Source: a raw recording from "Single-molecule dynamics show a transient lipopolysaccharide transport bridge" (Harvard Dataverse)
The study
The authors label one subunit at a time of the machine that carries LPS from the inner to the outer membrane (LptA, B, C, D or E) and film single molecules by TIRF microscopy in bacteria, inferred to be live Escherichia coli. The collection compares subunits and conditions, recording either movement (0.1 s per frame) or how long spots last (0.5-1.3 s per frame).

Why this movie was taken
It is one of several recordings for the LptC-LptA fusion comparison, and is the control. The cells carry an arabinose-inducible LptC-LptA fusion but received no arabinose. Grey: labelled LptB, the cytoplasmic ATPase of the inner-membrane complex (subunit inferred from strain numbers; tag and dye unknown). Cell outlines are not shown; only the cell side next to the coverslip is lit. 150 frames, 0.50 s apart, 0 to 74.8 s, from the start of a 200 s recording; no stimulus is recorded. A spot-rich 30.7 µm square, 0.080 µm per pixel, lightly smoothed, static background subtracted, fixed contrast, no bleach or drift correction. Brightness and spot counts are not comparable between movies. Spots can also vanish by bleaching, blinking or leaving the lit zone; some may be dye on the glass.

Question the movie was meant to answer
Without fusion induction, how long do LptB spots stay visible, and do they move?

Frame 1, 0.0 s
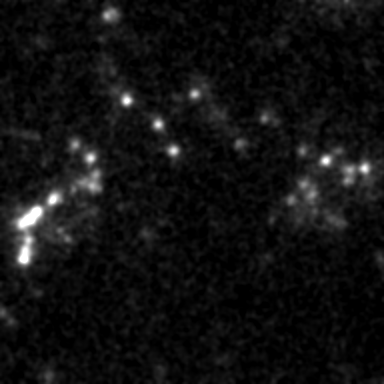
In these bacteria, LPS leaves the inner membrane through a machine that spans the envelope. From other work, two LptB subunits sit on its cytoplasmic face and burn ATP, driving LptF and LptG to extract LPS and pass it to LptC. LptA then forms a bridge across the periplasm to LptD-LptE in the outer membrane. A complex attached to that bridge should be held nearly still, whereas one without it should diffuse in the inner membrane, so LptB's motion can report indirectly on bridging. The LptC-LptA fusion would tie the first joint of the bridge together; here it is uninduced, so this control tests how long LptB stays visible and in place without it.

At the outset, LptB appears as separate compact spots, several strung in short rows that probably follow cells, as expected if some molecules stay put long enough to give a sharp image. Fainter haze around some groups could be LptB moving during the exposure, out-of-focus label or cell background. The saturated elongated patches are too bright and crowded to read as single molecules; they may be heavily labelled cells or clustered dye. One frame cannot separate bridged complexes from dye on the glass, nor show movement or lifetime.

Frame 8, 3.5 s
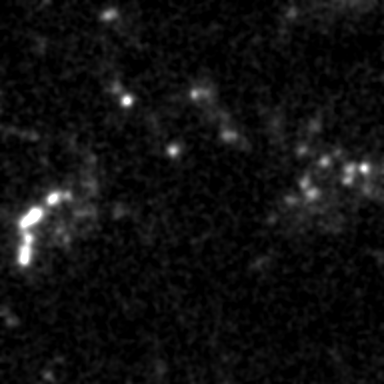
LptB now shows at least two behaviours: some molecules hold their place, while others drop out or blur within seconds. Two isolated spots in the central row stay sharp at the same positions throughout, as do several in the right-hand group, which is what complexes held by a bridge would do, though dye stuck to the glass would look the same. The spot between those two is gone by 0.5 s without a visible track. Beside the saturated patches, neighbouring LptB spots disappear one after another over about 3 s, leaving faint haze.

Staggered losses suggest independent events: a complex may come loose and diffuse too fast to form a spot, or its dye may bleach or blink. The haze changes shape between frames, and brief spots appear within it, including one near the end in a central cell. This favours some mobile LptB over purely static background, probably unbridged complexes slowing or being caught momentarily. Persistence over 3.5 s does not yet give a bridge lifetime.

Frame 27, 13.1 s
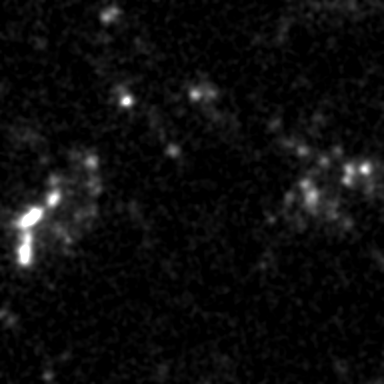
LptB keeps exchanging between held and mobile states, and even some spots that looked held now turn over. The brighter isolated spot in the central row has held its place for 13 s, as have several in the right-hand group. These could be bridged complexes or dye on the glass. One bright right-hand spot, however, goes dark at about 11 s, and LptB is back within 0.2 µm by 12.6 s at roughly half the brightness, from a blink or from another molecule stopping at almost the same place. The other isolated row spot keeps full brightness through 12.6 s and is half as bright only in the exposure at 13.1 s, which could be a partial dimming or a loss partway through that exposure.

Beside the saturated patches, one LptB spot sits still only from about 8 to 9.5 s within shifting haze. About 2 µm away another site lights up on and off between 7 and 12 s, and by 12.6 s LptB sits about 1 µm from it. A central-cell spot disappears and returns at the same site, from blinking or repeated capture. Two spots in a previously dark area last only seconds.

Mobile complexes that pause and move on would explain much of this, so without induction some LptB probably remains unbridged.

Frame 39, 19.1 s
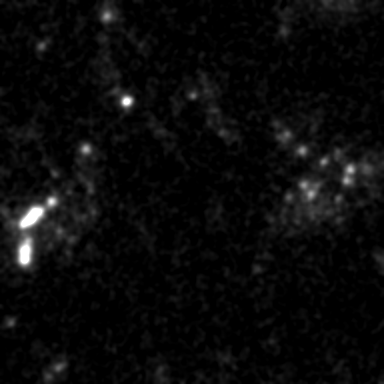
Held LptB molecules are now being lost too, most in a single abrupt step without a visible track. The isolated row spot that was half bright at 13.1 s is fully gone by 13.6 s, so that dimming was probably just the loss itself falling partway through one exposure. The brightest spot in the right-hand group instead flickers for several seconds and is gone by 17.1 s, leaving haze. The central-cell spot drops to about half its brightness at 18.1 s and stays in place. Because each complex carries two LptB subunits, that halving could be one of two dyes bleaching, though loss of a second molecule nearby would look similar. Sudden loss alone cannot separate bleaching from release into fast diffusion.

Several neighbours in the right-hand group and the bright isolated spot outlast these losses, now at 19 s. The elongated spot beside the saturated patches becomes dimmer and rounder at 17.6 s, as if one of two adjacent molecules went dark. A new spot appears at that same moment in a nearly dark part of the field and stays, either LptB caught there or dye landing on the glass.

In the neighbouring hazy area, the spot present at 13.1 s creeps about 0.8 µm by 14.6 s before it is lost, and others appear at different sites at 16.1 and 19.1 s, supporting slow movement and brief pauses by mobile, probably unbridged complexes.

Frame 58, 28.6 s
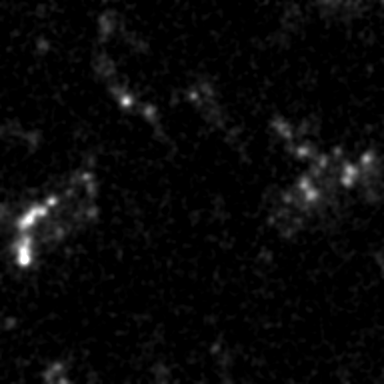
Some LptB stays held for nearly half a minute without the fusion, but its visible population is thinning. The bright isolated spot keeps its position yet drops by at least a quarter in brightness between 24.6 and 25.6 s, then stays dimmer. That suggests it carried more than one dye and that some bleached, rather than a complex coming loose. The upper saturated patch also fades and resolves into smaller spots along a line, so it probably holds several labels whose dyes are being lost. Several right-hand neighbours and the round spot beside that patch remain in place.

The spot at the far end of the central row is lost by 24.1 s, leaving diffuse signal, so release and bleaching both remain possible. In the hazy area, LptB signal gathers into an irregular patch from 24.1 to 27.1 s, then thins. In a central cell, spots appear at differing sites along its length at 22.1, 24.1 and 25.6 s. Both patterns favour mobile, intermittently slowed complexes, though the gaps prevent linking these spots to one molecule.

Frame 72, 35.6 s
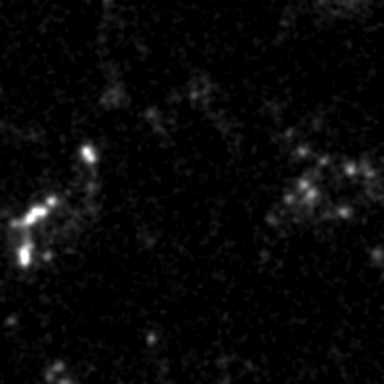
LptB turns over from both directions here: molecules are lost from established sites while labelled LptB also appears where there was none. Two central-row spots that were sharp at 28.6 s, one held from the start and one that had arrived about 2 s earlier, dim in the same exposure at 29.1 s and are gone by 29.6 s, too quickly to separate release into diffusion from bleaching or blinking. Their shared timing could be chance, or that part of the cell leaving the lit zone. The central-cell spot that had halved earlier stays at its site, looking weaker only in the last exposure.

The most striking arrival, at the edge of the hazy area near the saturated patches, builds up in two parts. One compact LptB spot appears at 33.6 s and holds, then a second settles about 0.7 µm from it between 34.6 and 35.6 s. Each is about as bright as other strong spots in the field, so they may be two complexes stopping side by side, though a labelled particle landing on the glass remains possible.

Several right-hand LptB spots and the round one beside the upper patch still hold position, while one of a close right-hand pair is lost at about 33 s and another spot appears nearby by the end. Without the fusion, then, some LptB remains in place beyond 35 s, though dye on glass remains possible.

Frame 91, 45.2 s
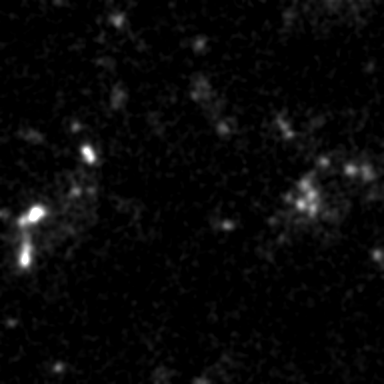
Long-held LptB molecules continue to be lost one at a time, while new ones settle close by and mobile ones keep making brief stops. The round LptB spot beside the upper saturated patch, in place since the start and round since a brighter neighbour went dark at 17.6 s, is last at full strength at 40.7 s and gone by 41.7 s. The patch brightens slightly at its near end around then, so a short move or merging is possible, as are bleaching and release. In the right-hand group, one spot held since the start is lost at 40.7 s while two neighbours hold throughout, so this loss is local rather than a drift in focus. The dense part of that group gains LptB instead: one spot settles by 42.7 s and a second by 43.7 s, and both are still there at 45.2 s, as new captures or dyes recovering would be.

Some LptB spots recur at or near the same places, one at 37.1 and 45.2 s but not between, from blinking or from recapture at a favoured site. Others appear in dark areas or haze and are gone by the next view, which favours short pauses by probably unbridged complexes. The two LptB spots that arrived side by side near the patches keep their positions and their 0.7 µm spacing for the rest of the interval, so both are held, to bridges, to each other or to the glass.

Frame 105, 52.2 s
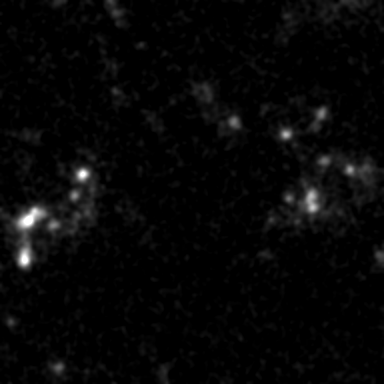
LptB keeps switching between brief holds and loss, and even its brightest pair proves temporary. The two LptB spots that had sat side by side since about 35 s hold through 47.2 s, then at 47.7 s both dim while the pair shifts and swings by about 0.2-0.3 µm, and at 48.2 s both are gone. Two molecules bleaching in the same half second is unlikely, and the movement fits better with the two leaving together, as one particle coming off the glass or as a patch of cell leaving the lit zone. A new LptB spot appears about 1.7 µm away by 51.2 s and brightens, but nothing links them.

In the right-hand area, an LptB streak gives way to a compact spot by 47.7 s that stays put to 52.2 s. This could be a moving complex captured by a bridge, or two adjacent labels becoming one. The dense group nearby loses two spots, a recent arrival by 48.2 s, apart from a brief return at 49.7 s, and one held since the start at 50.7 s, while two of its members and neighbours remain, so bleaching or release is local. In a central cell, one LptB spot wanders about 0.7 µm in short steps from 46.2 to 48.2 s before it disappears, and elsewhere LptB appears for only a second or two, consistent with short pauses by unbridged complexes.

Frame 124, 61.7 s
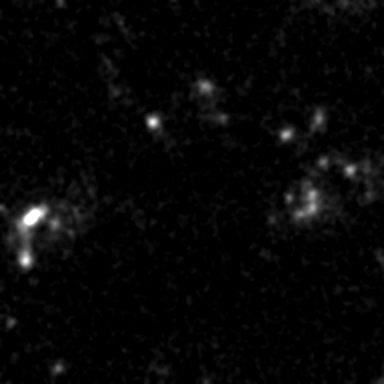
LptB now shows a site that fills, empties and refills before holding. In a central cell, an LptB spot appears at 53.7 s and is fully bright by 54.2 s. At 55.2 s nearly all of that added light has left the whole cell, and by 56.2 s the spot is back at full strength within about 0.2 µm, where it stays to 61.7 s. A complex that merely came loose should have left its light spread along the cell, so a dye blinking fits this gap better, though a brief exit from the lit zone followed by recapture at a favoured site is possible.

Near the saturated patches LptB leaves by moving. The bright spot that appeared by 51.2 s keeps its brightness while creeping about 0.4 µm between 52.2 and 53.2 s, is dimmer and further along at 53.7 s, and is gone at 54.2 s. Its dimmer neighbour shifts by nearly 1 µm and is last traced nearby before both are gone by 55.2 s. Movement before fading favours release over bleaching in place, although so slow a track means the molecule was still partly restrained. In another cell LptB reappears repeatedly near one site, with only haze at 58.7 s.

Several right-hand LptB spots hold throughout, so stable and mobile populations coexist. The upper saturated patch keeps changing where it is brightest, so some of its LptB probably moves or blinks.

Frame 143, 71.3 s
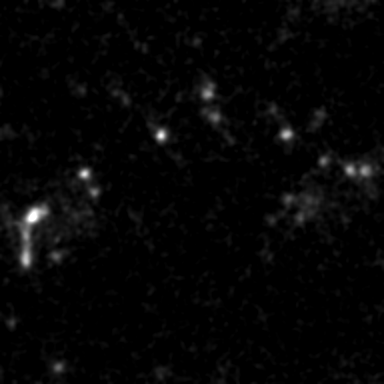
LptB that had been held now visibly moves. The sharp central-cell spot, which had settled by 56.2 s, keeps its place through 68.3 s, shifts about 0.4-0.5 µm and pauses at 69.3 s, stretches along its direction of travel at 69.8 s, and is compact again by 70.3 s, ending about 1.3 µm from where it began. The cell's total LptB light hardly changes during the move, and a right-hand spot stays fixed, so this is neither drift nor one label going dark as another arrives. A complex leaving one bridge, moving briefly and being caught by another would look like this, as would a complex slowed by some other obstacle; fixed dye on the glass fits poorly.

Near the saturated patch, one LptB spot appears abruptly at 63.8 s and holds, while a neighbour wanders by up to 0.7 µm and is lost by 68.3 s. A third appears at 68.8 s, creeps and brightens to 70.3 s, when a fourth is already present 1.6 µm away. Only the fourth remains from 70.8 s. Both were bright in the same exposure, so these are probably two molecules rather than one that jumped.

The dense right-hand group thins to haze, losing at 69.8 s a spot whose site had been occupied since the start, while nearby spots persist and one sharpens beside them. Without the fusion, then, holding appears reversible, so disappearance times may mix release with bleaching.

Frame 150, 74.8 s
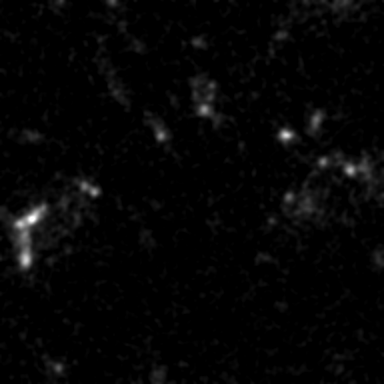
LptB ends this excerpt still exchanging between visible spots and haze. In the upper central cell, two LptB spots seen at 71.8 s give way to haze by 72.8 s, the cell's light falling by about 40%. The light recovers by 74.3 s, when a compact spot forms at a new site and stays for the last two exposures. Recovery at a different place argues against simple bleaching and suits release followed by another capture, though the dip means some label also blinked or left the lit zone. The sharp spot in the neighbouring cell holds until 74.3 s, then abruptly dims with a tail along the cell. About half of its light is lost from the whole cell and the tail was already there, so dimming by bleaching or blinking fits better than release within the cell.

Near the saturated patches, one LptB spot fades by 72.8 s while its neighbour stays; another appears about 1 µm from the lost site from 73.8 s, without a traceable link. One of the right-hand pair sharpens from 72.3 to 73.8 s and then blurs into haze while its partner holds.

Without the fusion, then, LptB stays visible from about a second to at least the full 75 s at one right-hand site, with mobile and held states coexisting. Turning those times into bridge lifetimes needs a bleaching control.

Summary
LptB works in pairs on the cytoplasmic face of the inner membrane, where its ATP hydrolysis drives LPS toward LptC and the LptA bridge. A bridged complex should stay nearly still; an unbridged one should diffuse. In these uninduced cells LptB showed both behaviours throughout. Within 3.5 s some spots held while others vanished or became shifting haze. Held spots were then lost, mostly in single steps: one row spot at 13.6 s, two in the central row together by 29.6 s, and right-hand ones at about 33, 40.7, 50.7 and 69.8 s. Other LptB paused only for a second or two. New spots also settled: two side by side, 0.7 µm apart, arrived one after the other from 33.6 s and left together by 48.2 s, and others joined the dense right-hand group at 42.7 and 43.7 s. Later, a central-cell spot appeared, went dark for about a second, held from 56.2 s, then moved about 1.3 µm between 68.3 and 70.3 s. Visible LptB thinned overall, by bleaching, release or both.

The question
The movie answers this partly. LptB visibility ranges from about a second to beyond the excerpt. Of 17 unsaturated spots present at the start, about half of the sites were still lit at 20 s, two fifths at 40 s and under a fifth at 70 s; another uninduced recording gave nearly the same fractions at 40 and 70 s. One bright and one dim right-hand site stayed lit essentially throughout, and a third went dark near 11 s and was refilled at half brightness from 12.6 s. Each could be one long-held molecule, repeated recapture or dye on glass. Most sharp spots stay put while visible, but some LptB moves, most clearly at 68.3-70.3 s. No bridge lifetime follows, because bleaching is uncorrected and the longest times are cut off. The effect of the fusion needs the matched induced recordings; one such field, with 19 spots, was too small to show a difference. Held LptB here probably uses unfused LptC and LptA, though leaky expression is possible.

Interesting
First, LptB may move from one bridge to another. The displacement at 68.3-70.3 s goes in two steps with a stretched intermediate, and the cell's light is conserved, so I am fairly sure of movement but not of bridging. Faster tracking with LptB and LptD labelled in two colours would show whether stops coincide with LptD.

Second, LptB returns at or near the same sites, for example at 37.1 and 45.2 s, or after a dark second at 55.2 s. Some places may favour capture, perhaps where LptD-LptE sits, but blinking is equally plausible, and likelier at 55.2 s, when the light left the whole cell. Fixed cells would measure blinking, and mapping LptD would test the sites. My confidence is low.

Third, some held LptB dims sharply without moving. A central-cell spot halved at 18.1 s and kept that level for over 20 s, and the bright isolated spot dimmed between 24.6 and 25.6 s. This could be one of the two labels in a complex bleaching, or two complexes sharing a site. I am fairly sure of the dimming, not the cause. Counting intensity steps at several laser powers, against a known single-dye standard, would test it.

